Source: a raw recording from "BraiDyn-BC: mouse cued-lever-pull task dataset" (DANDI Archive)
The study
Water-restricted, head-fixed mice (25 in the dataset) learned over 15 sessions to pull a lever with the right forelimb within 1 s of a tone and hold it for water. The collection relates cortex-wide activity to movement and to behavioural change during learning.

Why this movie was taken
It is one excerpt of many, not chosen for what it shows. Awake female VG1-GC#127 (VGluT1-Cre::Ai162, 216 days), training day 15. GCaMP6s in excitatory neurons reports population calcium, not single cells, through the intact skull. Left panel: blue-excited fluorescence, fixed contrast. Right panel: blue minus violet dF/F against each pixel's 25th percentile in the clip, -8.5% (black) to +24.4% (white); some blood-flow signal remains on vessels. Olfactory bulbs top, visual cortex bottom, left hemisphere left. 199 frames, 0-59.4 s, nine raw frames averaged per frame (about 0.3 s), so fast events blur. No spatial scale. Tones (0.2 s): 3.9, 20.0, 52.6 s (successful pulls) and 36.7 s (missed). Water: 4.3, 20.1, 53.0 s. Longer lever pulls: 4.2-9.4, 9.8-12.6, 20.0-28.2, 52.9-58.8 s; brief ones between. Main licking: 4.2-12.9, 20.0-31.3, 53.0-59.3 s.

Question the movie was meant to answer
Does dorsal cortical activity change around tones, pulls, licking and water, where and when, and do rewarded and missed trials differ?

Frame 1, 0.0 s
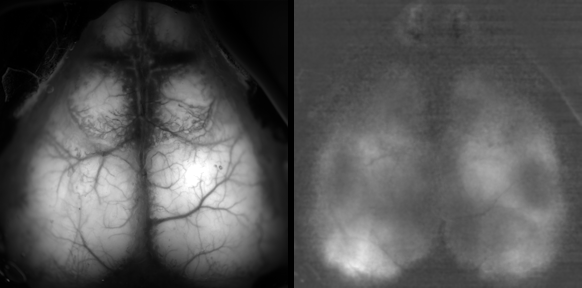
The excitatory neurons of the mouse's dorsal cortex are being read through the intact skull: when they fire, calcium enters and GCaMP6s brightens, so each patch sums the spiking and synaptic input of many cells, with superficial layers and their neuropil probably weighted most. GCaMP6s decays over roughly a second, so activity outlasts its cause. Frontal motor areas lie behind the olfactory bulbs, somatosensory cortex lies further back and to the sides, retrosplenial cortex flanks the posterior midline, and visual cortex occupies the back. Because motor and touch pathways cross, the right forelimb's pull should engage left sensorimotor cortex most directly, although in other widefield studies licking and body movement recruit both hemispheres. After 15 sessions, tone, pull and water should be linked; the test is how cortex responds to each, and whether a miss differs.

Now, almost 4 s before the first tone, cortex is already active. Posterolateral visual cortex is highest, about 18% above its low level on the left against 10% on the right. Forelimb and medial somatosensory populations are raised by roughly 7-11% on both sides, most in a right parietal-somatosensory patch, while frontal motor cortex is raised only mildly. A brief lever pull at 0.1 s and above-average body movement could contribute, so this need not be spontaneous.

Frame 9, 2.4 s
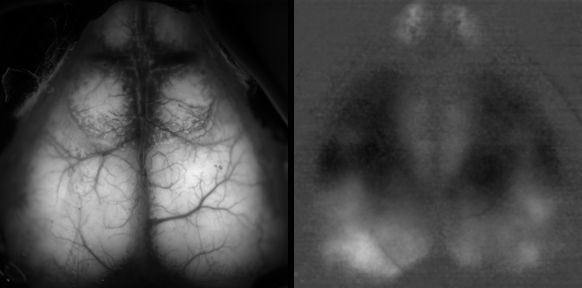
Before any tone or water, cortex shifts its activity from sensorimotor to medial frontal and posterior areas, then starts to fall quiet. Frontal and forelimb somatosensory populations drop to or below baseline by 0.6 s. From 0.9 s, paired strips beside the midline, probably medial secondary motor and cingulate cortex, rise to about 8% at 1.2-1.8 s, and medial and lateral somatosensory and retrosplenial cortex rise with them, while lateral frontal cortex stays below baseline. By 2.4 s the strips are back near baseline and lateral frontal and somatosensory territories lie 2-6% below it.

The near mirror symmetry suggests a shared drive, probably callosal and thalamic coupling or a shift in arousal, rather than a one-sided forelimb command. The load sensor reports above-average body movement over the first 2 s and almost none from then on, so the quietening probably partly reflects a movement ending. Visual cortex stays raised, still more on the left. The olfactory bulbs rise and partly subside, possibly with sniffing, which is not measured here. The brief 1.5 s flash along midline vessels is more likely blood flow or motion than neuronal calcium.

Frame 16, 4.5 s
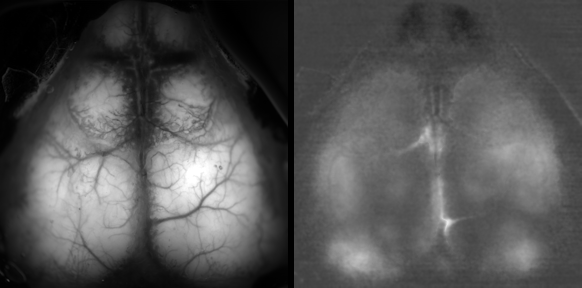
Cortex moves from a deep, symmetric lull into broad activation as the first trial begins. Lateral frontal and somatosensory populations keep falling to a trough near 3.0 s, about 8% below baseline. The mouse is almost still at this time by the load sensor, so loss of movement and its touch feedback probably contributes to this pause in excitatory firing. Lateral somatosensory cortex has recovered to near baseline by 3.9 s while medial somatosensory cortex is only starting, so the tone at 3.9 s cannot have begun the recovery.

The tone itself brings little immediate change. The rise steepens in the frame starting at 4.2 s, and by 4.5 s frontal and lateral cortex are raised on both sides, most extensively in right somatosensory cortex. Since the right limb pulls, this is not the left-dominant response I expected. Pull, licking and water begin within 0.1 s of each other, so their contributions cannot be separated; bilateral orofacial movement and its touch feedback probably contribute. Posterolateral visual cortex stays raised, now more evenly between sides, while the olfactory bulbs fall below baseline.

The midline sinus and joining veins brighten abruptly at 4.2 s, probably from movement-related blood shift or brain motion, not neuronal calcium.

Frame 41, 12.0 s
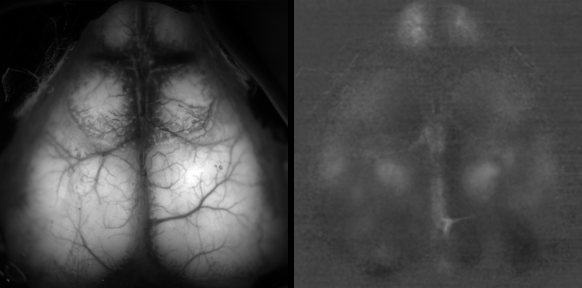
The cortex reaches a broad sensorimotor peak within about a second of pull, licking and water, then narrows to paired patches. At 5.1-5.4 s frontal and somatosensory populations are strongly active on both sides, but right forelimb and medial somatosensory cortex reach about 22-24% against 12-16% on the left, the side opposite the pulling limb. A round medial frontal territory in each hemisphere stays lower. By 6.9 s the frontal and lateral drive has eased, leaving medial somatosensory patches, strongest on the right. Their position suggests hindlimb or trunk representation, perhaps with forelimb. The load sensor reads well above average from 4 to 8 s, so whole-body movement, postural bracing and their touch feedback fit this bilateral, right-leaning pattern.

At 8.4 s most of this activity is spent although pull and licking continue, so holding the lever does not require sustained broad activation. Visual cortex, nearly quiet at 6.9 s, rises again on both sides near 8 s and dips below baseline from 9.9 s; arousal or eye movement may explain this. The somatosensory patches return as the second long pull begins, peaking at 10.2 s at about 15% on the right and 11% on the left, then fade to near 5% on both sides by 12.0 s although that pull is still held. The olfactory bulbs switch from suppressed to raised, out of step with sensorimotor cortex.

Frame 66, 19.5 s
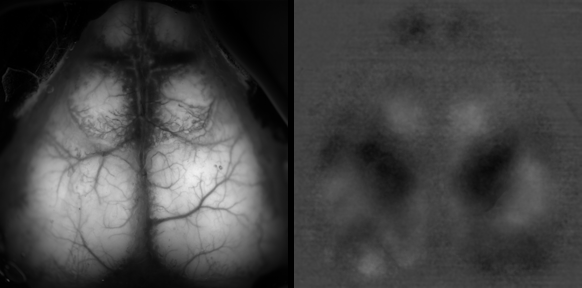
Between trials, sensorimotor cortex swings between broad activation and deep suppression, largely in step with how much the mouse moves. At 13.2-13.5 s, just after the long pull and main licking end, frontal and lateral populations rise on both sides alongside the paired medial somatosensory patches; release, brief movements or lingering calcium could contribute. By 14.4 s those patches lie below baseline, flanked by active lateral somatosensory spots, possibly whisker or face territory, and by raised medial frontal patches. At 14.7-15.3 s suppression is deep and broad on both sides while the load sensor is low.

A brief pull with licking at 15.5-16.1 s ends this lull: by 15.6-15.9 s the somatosensory patches are active again, the midline sinus brightens, and the right patch reaches about 14% by 16.8 s as body movement rises well above average. No tone or water is involved, so movement alone can drive the recovery. Left visual cortex then climbs and stays high at 18.3 s.

At 19.5 s, half a second before the next tone, medial somatosensory cortex is suppressed again on both sides, about 6% below baseline, with little body movement, as medial frontal cortex rises slightly. The same opposition at 14.4 s, far from a tone, argues against specific tone anticipation. The olfactory bulbs drop from raised to suppressed after 18.3 s.

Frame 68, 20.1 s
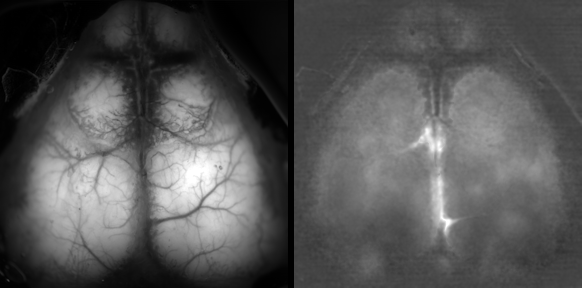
The cortex leaves its deep lull for broad, bilateral activation around the second trial's onset. At 19.8 s the medial somatosensory troughs are already shallower, while frontal and lateral somatosensory populations rise. By 20.1 s the troughs have filled in and a moderate increase of about 7-9% spans frontal and sensorimotor cortex on both sides, without the left dominance expected of a right-forelimb command. The focal left visual activity persists but stands out less.

Tone, pull and licking all fall at about 20.0 s. With 0.3 s averaging, the 19.8 s frame may include them, so I cannot say whether recovery led the tone. A pull this close to the tone may have been prepared or begun before the mouse heard it. Water, at 20.1 s, is too late to explain the start of the rise.

The midline sinus and joining veins flare again, as at the first pull and the brief pull between trials, which ties this signal to movement. It is probably the large veins losing haemoglobin, and so absorbing less light, rather than calcium; locomotion does this early to draining and meningeal veins in other mice [PMC11931294]. Bone edges show faintly, but the brain image hardly shifts, so motion is unlikely to explain the diffuse cortical rise.

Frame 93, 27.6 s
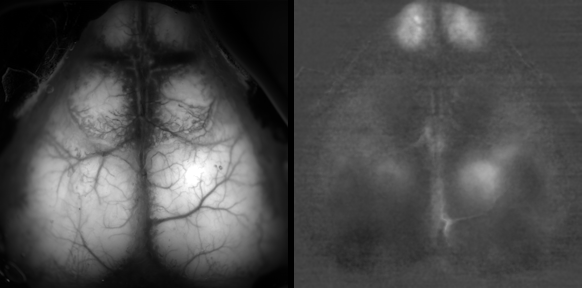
The cortex repeats the first rewarded trial's sequence: a broad sensorimotor peak just after pull, licking and water, then contraction to paired somatosensory patches. The peak comes at 20.4-20.7 s, when anterolateral frontal populations reach about 14% on both sides, lateral spots, possibly face or mouth cortex, join in more strongly on the right, and the round medial frontal territories rise less. By 21.3 s the frontal response has halved and by 22.5 s most of it is gone although pull and licking continue, so the broad phase follows movement onset and reward, not sustained holding.

The remaining patches then become lopsided. The left one weakens, while the right strengthens anterolaterally from 26.1 s and then flares more posteromedially, peaking at 27.0-27.3 s and still raised at 27.6 s, perhaps shifting from forelimb toward hindlimb or trunk representation. Right cortex mainly serves the left body, and body movement stays above average through the hold, so this probably reflects left-limb or postural adjustment and its touch feedback, not the pulling limb.

Left visual cortex, slightly raised at 21.3 s, falls below baseline by 22.5 s; posterior cortex on both sides dips again at 25.2 s. The olfactory bulbs climb unevenly to a strong peak at 27.6 s, perhaps with sniffing, as they also rose late in trial one.

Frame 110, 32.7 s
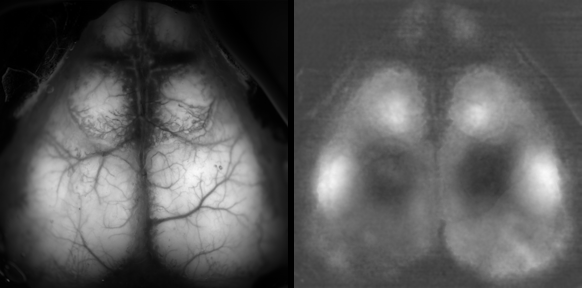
Left sensorimotor cortex now gives the clearest left-dominant response so far, but only after the long pull ends at 28.2 s. A patch in left forelimb-somatosensory territory, probably reaching motor cortex, starts at 28.5 s and builds to about 19% by 30.6 s, spreading medially by 30.9 s, while right forelimb cortex stays near 2%. Its side fits the right forelimb. A brief pull at 29.9 s falls inside the rise but does not start it, so release or repositioning of the limb, with touch feedback, is more likely. Left visual cortex is suppressed meanwhile.

As licking ends at 31.3 s the network switches: posterolateral visual spots jump on both sides in the frame starting at 31.2 s, and the left patch fades to a quarter of its peak by 32.1 s. At 32.7 s paired medial frontal and lateral somatosensory areas become strongly active, about 14% and 21%, around medial somatosensory cortex that stays near baseline. This frame includes the start of another brief pull at 32.8 s, with licking from 32.9 s, so the burst accompanies a movement rather than simply the end of licking. The body as a whole moves little, so a whisker or facial movement with the pull is plausible; whisker motor and barrel cortex are strongly coupled in other studies. The olfactory bulbs subside.

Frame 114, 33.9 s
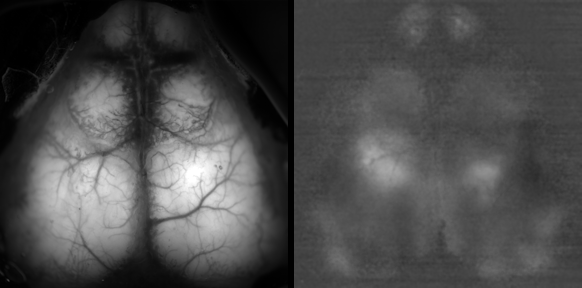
The cortex flips from the medial frontal and lateral somatosensory state back to paired medial somatosensory activity, in about a second, around a brief pull at 32.8-33.3 s with licking at 32.9-33.6 s. The frontal and lateral populations peak at 33.0 s, lose more than half of their signal by 33.3 s and are largely spent by 33.6 s. This is fast for GCaMP6s, so firing probably stopped abruptly, with residual blood-flow signal perhaps deepening the fall.

Medial somatosensory cortex edges up by 33.0 s, while the lateral populations are still strengthening, so the two networks are not a strict seesaw. Small central patches emerge on both sides at 33.3 s and grow by 33.9 s, when right lateral cortex dips slightly below baseline. The left patch becomes broader, spanning probable forelimb and hindlimb territory, about half a second after the lever is released. That side and timing fit feedback from the right limb, as after the second trial's long pull, though the limb itself is not shown.

The next tone is almost 3 s away and no water comes, so neither triggered the switch. Posterolateral visual spots persist, and the olfactory bulbs rise modestly again.

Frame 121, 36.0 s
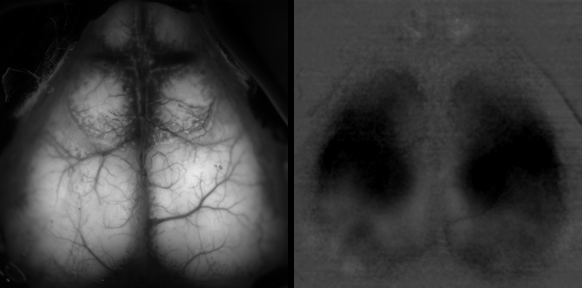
The cortex slides from paired somatosensory activity into a deep bilateral lull just before the third tone. The right medial somatosensory patch broadens to match the left at 34.2 s, but both fade by 34.8 s. From 35.4 s their territory falls below baseline, and by 36.0 s suppression spans lateral frontal and somatosensory cortex on both sides, about 8% below baseline. Blue-excited fluorescence dims there by a similar amount, so violet subtraction alone did not create the trough. The load sensor is low throughout, so shared withdrawal of excitatory drive as the body stills is likely, perhaps with a fall in arousal.

Visual cortex follows its own course: the right side activates broadly from 34.2 to 34.8 s and is quiet by 35.4 s, when a left posterolateral patch rises, then fades by 36.0 s. This handover shows the earlier left bias was not fixed. Retrosplenial strips stay near baseline, and the olfactory bulbs subside.

Lulls also preceded both rewarded tones, so a lull alone cannot predict the outcome of the coming trial.

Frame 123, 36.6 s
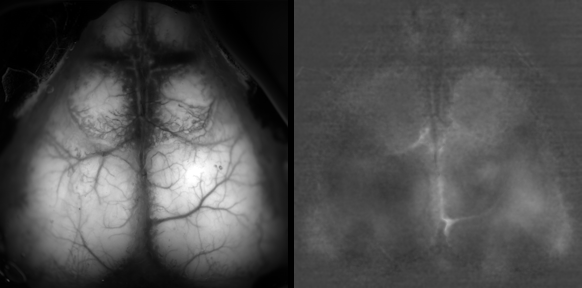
The cortex climbs out of its deep lull before the third tone, so this recovery cannot have been started by that sound. At 36.3 s the lateral suppression is already shallower and a right posterolateral somatosensory patch, possibly whisker cortex, flares while its left counterpart stays low. Medial frontal cortex also recovers, more on the right. Visual cortex briefly dips on both sides. The mouse begins to lick at 36.4 s, without pulling, so orofacial movement that starts just before the tone is the likely drive.

By 36.6 s the troughs have largely filled in, a modest rise of 2-4% spans frontal cortex, and activity on the right spreads to the posterolateral margin. This frame also includes the 36.7 s tone, so a sound response near auditory cortex is possible but cannot be told from the licking.

The midline sinus and joining veins flare as at both rewarded pulls, so that signal needs neither a pull nor water. Licking or the movement around it is enough, probably by shifting blood out of the large veins.

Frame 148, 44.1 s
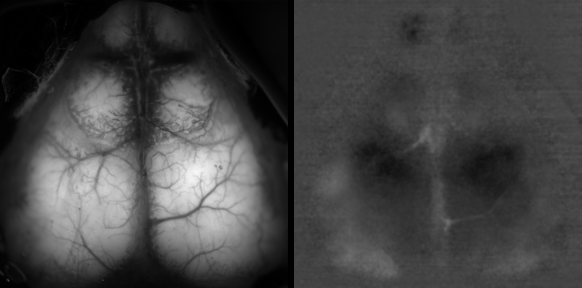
On the missed trial, cortex gives a smaller, shorter version of the broad rise seen after rewarded pulls. Averaged over frontal, forelimb and medial somatosensory cortex it peaks near 7% at 37.2 s, about half the 13-17% of the two rewarded trials so far, with left forelimb cortex near 10%. By 37.8 s frontal cortex is back at baseline while a right medial somatosensory patch and both visual cortices remain active. The rise began before the tone with a half-second of licking, and matches in size the response to the brief pull at 15.5 s, so movement explains it without a tone response. With no pull or water and only short licking, one miss cannot say which matters.

The cortex then cycles with movement. Paired somatosensory suppression with active lateral spots holds through 39.0-39.9 s while the body is quiet. A strong bilateral visual surge starts at 39.6 s, before a brief pull and licking at 40.1 s, and peaks at 40.2 s; it may reflect arousal or eye movement. Somatosensory cortex recovers after that bout, frontal cortex dips by 42.9 s, and another somatosensory trough forms by 44.1 s. The 39.0 s state occurs without immediately preceding licking, so it is not specific to the end of licking.

The midline sinus brightens with the pull and licking at 40.1 s and again as a pull starts at 44.3 s, as at earlier movements.

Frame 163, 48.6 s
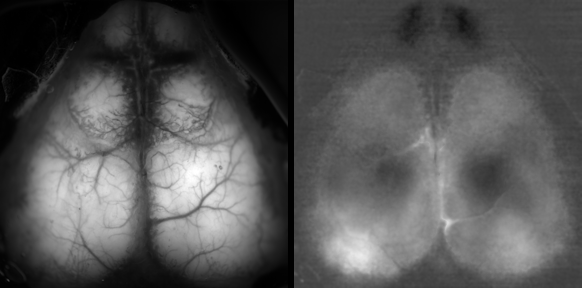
Away from any tone or water, the cortex runs a full cycle between two brief pulls and then strongly recruits its midline network. A pull with licking at 44.3-44.9 s lifts the somatosensory troughs, and by 45.0 s activation is broad and bilateral, strongest at about 10% in right forelimb cortex, so a broad rise is not specific to reward. Frontal activity fades first and falls below baseline by 46.2 s, while visual cortex strengthens on both sides, the left to over 20% by 47.1 s.

At 46.8 s medial frontal patches and lateral somatosensory spots come on abruptly around falling medial somatosensory cortex, the state that may involve whisking; no pull or lick is recorded. The spots fade within 0.6 s while the medial suppression deepens to 7-8%. By 48.0 s activity forms a continuous band through probable cingulate and retrosplenial cortex into visual cortex, ahead of the next pull at 48.4 s. In other studies these midline areas are coupled and often oppose somatomotor cortex, which fits here. At 48.6 s, with pull and licking under way, the troughs are filling as frontal activity spreads.

The olfactory bulbs are suppressed from 46.8 s, but the sinus flares only around 48.3 s, so the two signals need not share a blood-volume cause.

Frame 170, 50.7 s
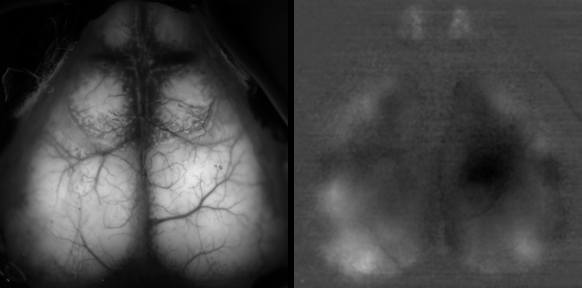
The cortex passes its activity from the midline network to the anterolateral margin as a brief pull and licking end, then falls into a lopsided lull. The medial somatosensory troughs have filled by 48.9 s, while cingulate-retrosplenial and visual activity weaken through 49.2 s. Licking stops at 49.3 s and the pull at 49.4 s. At 49.8-50.1 s bands along anterolateral frontal cortex rise to about 10-12% on both sides, with a lateral spot on the right, probably face or mouth cortex. Since no lick contact accompanies them, jaw, tongue or whisker movement after the bout is plausible but not shown.

The bands fade by 50.7 s as right medial somatosensory cortex falls, starting at 50.4 s and reaching 7% below baseline. The left dips only slightly, while left lateral somatosensory and visual spots stay active. Earlier troughs were mostly paired, so the two hemispheres do not have to enter suppression together.

The sinus returns to baseline between 49.2 and 49.8 s, as the licking ends, and the olfactory bulbs switch from suppressed to raised over the same second, which may be coincidence.

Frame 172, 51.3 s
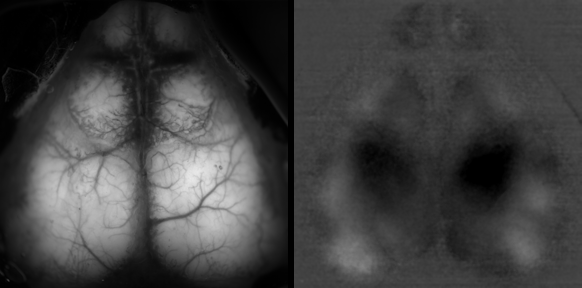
The left somatosensory cortex now follows the right into suppression, turning the lopsided lull into a paired one. A left trough appears at 51.0 s and deepens by 51.3 s, over probable forelimb and hindlimb territory, while the right trough reaches the bottom of the display range. The left lags the right by about 0.3 s in forelimb and 0.6 s in more medial territory. Callosal conduction takes only milliseconds to tens of milliseconds, so slow loss of shared drive, or touch input falling on one side of the body first, is more likely, though blood flow may shape the depth. Body movement is low, in line with earlier lulls.

Lateral activity changes sides: the left spot fades as a right one, possibly whisker cortex, emerges. Posterolateral visual spots persist, the right peaking near 51.0 s, so this is not a cortex-wide shutdown. Anterolateral frontal bands weaken, and medial frontal cortex is not raised, with the tone still 1.3 s away.

The olfactory bulbs lose their raised signal, the left first, without a clear sinus flare, so a shared blood-volume cause remains uncertain.

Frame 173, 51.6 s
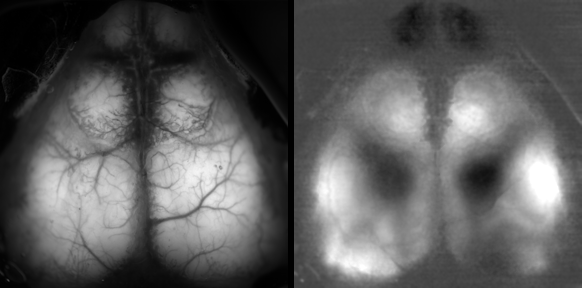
The cortex abruptly recruits its paired medial frontal and lateral somatosensory network while medial somatosensory cortex stays suppressed. Within one 0.3 s step, both medial frontal patches rise from just below baseline to 15-18%. The lateral somatosensory spots, probably barrel cortex, reach 21-24%, and the right one hits the top of the display range. Blue-excited fluorescence alone rises as much, so blood-flow correction did not create the burst. Such near-simultaneous onset suggests a shared drive. No pull or lick is recorded and body movement is low, so a whisking bout with its own movement feedback still fits best, though whiskers are not shown.

The medial somatosensory troughs look smaller and shallower, the left more so, but light scattered from strongly active neighbours could add a few percent there, so this need not be recovery. Retrosplenial cortex rises, more on the left, and left posterior visual cortex activates broadly to about 20%.

With the tone 1.0 s away, this could be called anticipation, but similar bursts occurred at 33.0 s with a brief pull and at 46.8 s far from any tone.

The olfactory bulbs fall sharply with at most a small sinus rise, further weakening a shared blood-volume cause.

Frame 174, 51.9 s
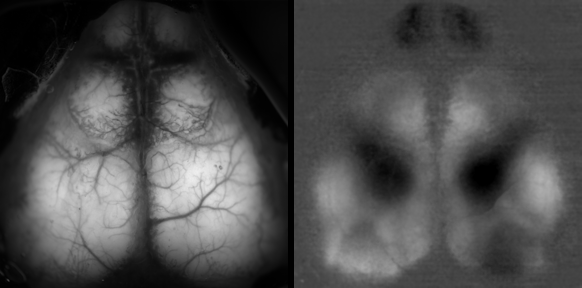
The medial frontal and lateral somatosensory burst collapses almost as fast as it arose. Both medial frontal patches and the probable barrel territories lose more than half of their signal in 0.3 s, to about 6-11%, so the drive was probably a brief volley, as from a short whisking bout. GCaMP6s usually clears more slowly than this, so the suppression that is spreading through the neighbouring cortex probably pulls the signal down as well. The burst near 33.0 s fell at the same pace, and the image does not move, so motion is an unlikely cause of either.

The medial somatosensory troughs deepen again on both sides, reaching the display floor on the right and extending anterolaterally toward probable forelimb and motor cortex.

Left visual cortex weakens and part of the right dips below baseline, while the retrosplenial strips stay modestly raised. With the tone 0.7 s away, medial and forelimb somatosensory cortex is low again, as before earlier tones, rewarded or missed, although frontal and lateral areas have not yet joined.

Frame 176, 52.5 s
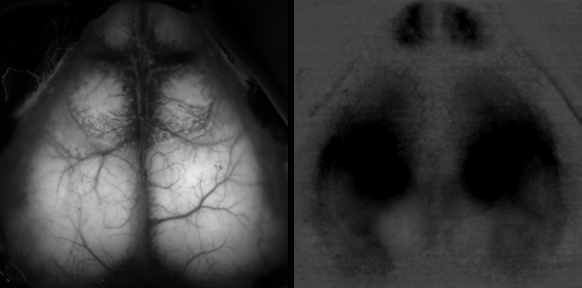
The cortex falls into a deep, bilateral sensorimotor lull as the last tone approaches. By 52.2 s the medial frontal patches are back near baseline, the probable barrel territories are spent, and the somatosensory troughs have spread anterolaterally, reaching the display floor over probable forelimb and hindlimb cortex on both sides. By 52.5 s the lateral spots are swallowed and frontal cortex is 4-6% below baseline.

The spread was well under way by 52.2 s, so the 52.6 s tone did not cause it. Blue-excited fluorescence alone dims by about 7-8% in these territories, so firing probably fell, perhaps as whisking and body movement and their touch input ended.

Visual cortex weakens too, but the retrosplenial and posteromedial territory stays nearer baseline, so suppression is selective. A similar lull preceded the missed tone, so it does not predict the outcome of this trial. The olfactory bulbs stay suppressed.

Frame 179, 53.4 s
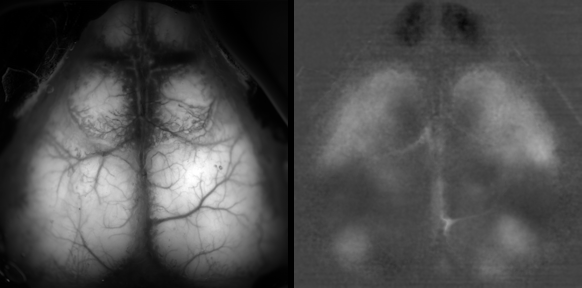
The cortex swings from its deep lull into the frontal and lateral activation that accompanied both earlier rewarded pulls. The somatosensory troughs begin to shrink by 52.8 s, after the 52.6 s tone, and have nearly filled by 53.1 s. This is the only trial in which recovery clearly follows the sound, but one case cannot exclude spontaneous rebound, and the 52.8 s frame may include the 52.9 s pull.

By 53.4 s, anterolateral frontal and lateral somatosensory populations are strongly active on both sides, peaking at the right lateral end, probably face or mouth cortex. Anterolateral motor cortex drives licking in other studies, so licking from 53.0 s fits this symmetric response better than a right-forelimb command. The round medial frontal territories again stay lower, and medial somatosensory cortex only reaches baseline. Posterolateral visual spots emerge on both sides, perhaps with arousal.

The midline sinus flares by 52.8 s, before the neuronal rise, as at earlier trial onsets; early movement or blood shift is likely. The olfactory bulbs briefly recover, then fall again.

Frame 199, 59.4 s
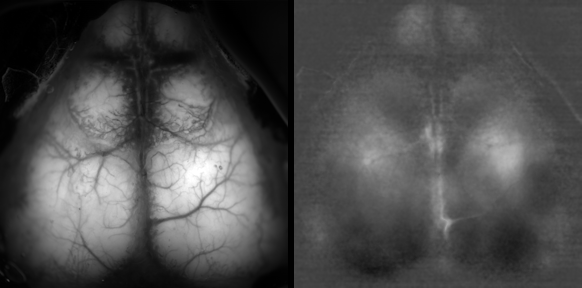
The cortex completes the rewarded sequence a third time: broad activation after pull, licking and water, then contraction to somatosensory patches. The peak is near 54.0 s, with forelimb cortex at about 14% on both sides, and at 54.3 s frontal and lateral populations remain active around the quieter medial frontal territories, while medial somatosensory patches join in. By 55.5 s most of this has faded although pull and licking continue, so sustained holding again needs no broad response.

Forelimb cortex revives on both sides at 56.1-56.7 s, then becomes right-biased: the right stays near 8-11% from 57.3 to 58.8 s as the left falls to baseline, probably reflecting left-limb or postural adjustment. At 59.1-59.4 s, after the pull ends at 58.8 s, both patches strengthen, the right more. A left forelimb response to release is plausible, but this is not the left dominance seen after trial two. Visual cortex varies independently, dipping on both sides at 56.4 and 59.4 s.

The sinus is bright while the olfactory bulbs are suppressed at 56.4 s and brightest when they are raised at 57.3 s, arguing against a fixed opposite relationship. Three rewards and one miss support a repeatable rewarded-pull sequence, but cannot separate reward from movement.

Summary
Excitatory neurons across the dorsal cortex work as coupled, largely bilateral networks whose summed firing GCaMP6s reports with about a second of lag. Forelimb and medial somatosensory cortex follow how much the mouse moves: their 2 s averages rise and fall with the load sensor (rank correlation 0.56-0.78), whereas medial frontal, lateral somatosensory and visual areas follow it weakly or not at all. Sensorimotor cortex sank into lulls, about 5-8% below baseline, when body movement was low, including before all four tones (about 3.0, 19.5, 36.0 and 52.5 s). After each rewarded pull it entered broad frontal and sensorimotor activation (5.1-5.4, 20.4-20.7, 54.0 s), then narrowed to somatosensory patches while pull and licking continued. The missed trial showed a rise about half as large, at 37.2 s. Brief unrewarded pulls with licking (15.5, 40.1, 44.3 s) also ended lulls. Other states were a medial frontal-lateral somatosensory burst (33.0, 46.8, 51.6 s), a visual surge (40.2 s) and a cingulate-retrosplenial band (48.0 s). Activity was often symmetric, but right forelimb or medial somatosensory cortex dominated the first peak and late holding. The clearest left-dominant response came after release, at 30.6 s.

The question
Partly answered. Activity changes around all three rewarded pulls: frontal and sensorimotor cortex rise bilaterally to a mean of 11-17% within about 1.5 s, then contract. On the miss, recovery begins before the tone, with licking at 36.4-36.9 s, and reaches only about 7%, the size of the response to brief pulls without a tone (5-8%). So outcomes differ here in size and duration, but the miss also lacks a pull, water and sustained licking, and tone, pull, licking and water nearly coincide on rewarded trials. Recovery clearly followed the tone only once (52.8-53.1 s), in a frame that includes the pull, and no tone response can be isolated. One miss cannot establish a general difference. The midline sinus brightens with pulls and licking throughout, probably as large veins lose blood during movement [PMC11931294], so it is not a neuronal response.

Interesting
First, medial frontal and lateral somatosensory cortex can become active around quiet or suppressed medial somatosensory cortex and then collapse within 0.3-0.6 s (33.0-33.6, 46.8-47.4, 51.6-52.2 s). One burst came with a brief pull and licking, two with neither, all with below-average body movement. This may be a whisking network: the left lateral spot overlaps cortex that favoured the right whisker pad in this mouse under anaesthesia, although slow waves blur that test. Some GCaMP6 lines show brief abnormal discharges, typically absent in visual cortex [PMC5604087], which joins at 51.6 s. I am fairly sure of the pattern, unsure of the cause. Whisker video and whisker trimming would test it.

Second, lulls precede all four tones, rewarded or missed. They fit stillness, but lulls also occur elsewhere (15.0, 39.0-39.9, 47.1-48.3 s), and in clips from other trained mice, and from this mouse early in training, some tones come without one. Confidence in any link to the tone is low. Comparing lull timing against shuffled tones across sessions, with body movement as a covariate, would test it.

Third, right forelimb or medial somatosensory cortex, ipsilateral to the pulling limb, outlasts the left late in holding (26.1-27.6, 57.3-58.8 s). Left-limb bracing could explain it. I am moderately sure of the bias here, but another trained mouse leaned left while holding, so it may be individual. Left-paw force sensors, or switching the pulling limb, would show whether it follows posture.

